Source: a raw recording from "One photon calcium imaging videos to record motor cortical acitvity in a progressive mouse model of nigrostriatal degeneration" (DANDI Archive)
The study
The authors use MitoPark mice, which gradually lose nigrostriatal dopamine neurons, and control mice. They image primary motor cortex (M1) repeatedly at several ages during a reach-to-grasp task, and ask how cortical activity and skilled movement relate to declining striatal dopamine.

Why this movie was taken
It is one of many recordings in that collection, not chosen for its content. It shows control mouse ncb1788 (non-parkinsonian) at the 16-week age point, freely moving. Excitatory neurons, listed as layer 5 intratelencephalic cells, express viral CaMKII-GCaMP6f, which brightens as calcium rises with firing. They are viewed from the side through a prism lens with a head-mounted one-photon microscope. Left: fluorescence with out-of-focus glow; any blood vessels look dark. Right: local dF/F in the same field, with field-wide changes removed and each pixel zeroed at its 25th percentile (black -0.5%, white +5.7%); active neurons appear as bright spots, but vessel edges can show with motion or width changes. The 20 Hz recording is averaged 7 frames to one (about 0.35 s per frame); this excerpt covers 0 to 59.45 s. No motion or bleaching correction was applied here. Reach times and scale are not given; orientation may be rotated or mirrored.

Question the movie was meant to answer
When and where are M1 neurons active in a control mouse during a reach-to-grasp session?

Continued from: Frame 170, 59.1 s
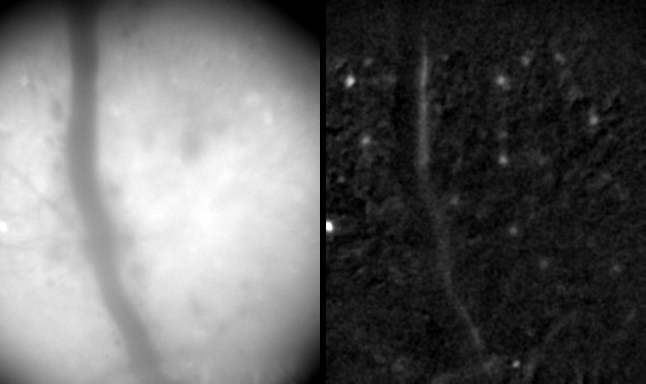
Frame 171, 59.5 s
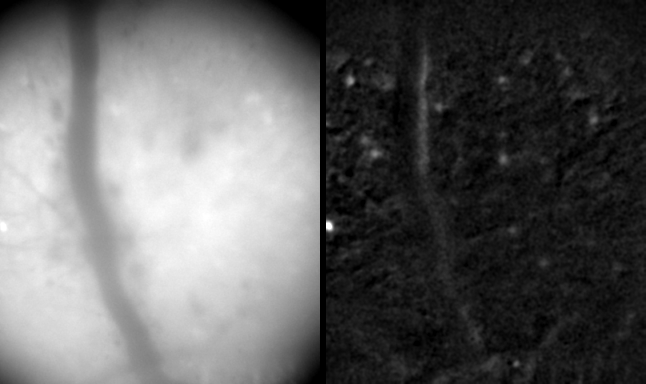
The wave of recruitment seen at 58.4 to 59.1 s is already subsiding as two more neurons switch on. Across the vessel, several cells dim together, and a weak one close to the vessel is lost. Losing signal within about 0.35 s fits brief bursts followed by rapid calcium clearance. The edge neuron stays intense, also in raw fluorescence, so it probably keeps spiking.

In the strip, one cell fades as a spot directly beside it brightens. The first remains visible in place, so these are probably two neighbouring neurons rather than one displaced cell. A compact spot just across the vessel also rises from near background. The vessel's margin still glows on the same side and established cells hold position, which favours real onsets, although relief texture persists and one frame cannot confirm them.

Over this minute, firing kept passing among small, changing groups, with a few neurons bursting for seconds. Whether these patterns follow reaches remains unknown without behavioural timing.

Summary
Excitatory neurons, listed as layer 5 intratelencephalic cells, turn synaptic input into spikes. Spiking admits calcium, which GCaMP6f reports as a brightening that fades as the calcium is cleared. Here, firing stayed sparse and passed among small, changing groups on both sides of a large vessel. A few cells were active at 0 s, and a local cluster rose together at 5.6 to 5.9 s. Activity then moved across the vessel, with broad co-activation around 12 to 13.6 s, one cell dominant at 14.3 s and new local clusters at 16 to 17 s. From 27 s long bursts dominated in the strip beside the vessel: one neuron was strong from about 29 to 39 s, alongside touching edge cells and two far-end neurons. Another strip neuron, already active at 0 s, fired again at 40 to 46 s and 48 to 55 s. Scattered cells shared the field at 47.2 s. After a lull near 57 s, neurons on both sides came on by 58.4 s and began to subside at 59.5 s, while an edge neuron stayed intense. Several cells clearly re-fired at the same site.

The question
The movie answers this partly. Activity occurred throughout the minute, in scattered neurons on both sides of the vessel and near the far end of the field. The strongest, longest signals were mostly in the strip and at the far end (35.0 and 59.5 s); brief, staggered bursts were common across the vessel (14.3 and 47.2 s). Tissue movement never exceeded about a tenth of a soma's width, so it explains the glowing vessel margins and relief texture (20.3 and 35.0 s) but not the compact spots. Focus changes could still alter brightness. Removing field-wide changes could hide truly global activity. In other mice, layer 5 intratelencephalic neurons in motor cortex strongly represent a learned forelimb movement (PMC10601372), but reach times are missing here, so the movie cannot link firing to reaching, and one control session shows nothing about dopamine loss.

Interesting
1. Some strip neurons stayed bright for seconds: about 24% of bright episodes there lasted over 3 s, against 6% across the vessel. A clip from the same mouse at 20 weeks does not repeat this (9% and 12%), so it probably reflects a few cells bursting in this session and not a fixed property of the strip. Confidence is high for this clip, low for any general rule. Event durations across many sessions, with cells matched over days, would test it.

2. One strip neuron's signal halved in 1.4 s at the start but took about 3.5 to 4 s after its later long bursts. Clearance in one cell should not change that much, so firing probably tapered off, though calcium overload could slow recovery. Confidence is moderate. Spike recording with imaging would separate these. Neighbours that rose together and then diverged (5.6 to 7.3 s, 53.2 to 54.6 s) likewise suggest shared input followed by cell-specific firing.

3. Thin processes on both sides of the vessel mostly left their somata toward the same end, roughly along the vessel (11.9, 26.6 and 54.9 s), like parallel apical dendrites. If so, the vessel follows cortical depth. Confidence is moderate; histology would settle it. A branched signal at the vessel behaved differently, spreading over a second or more from 40.9 s, with the segment over the vessel fading over several seconds. It could be dendrites, or an astrocyte if expression leaked (low confidence); an astrocyte marker and sparse labelling would test it.

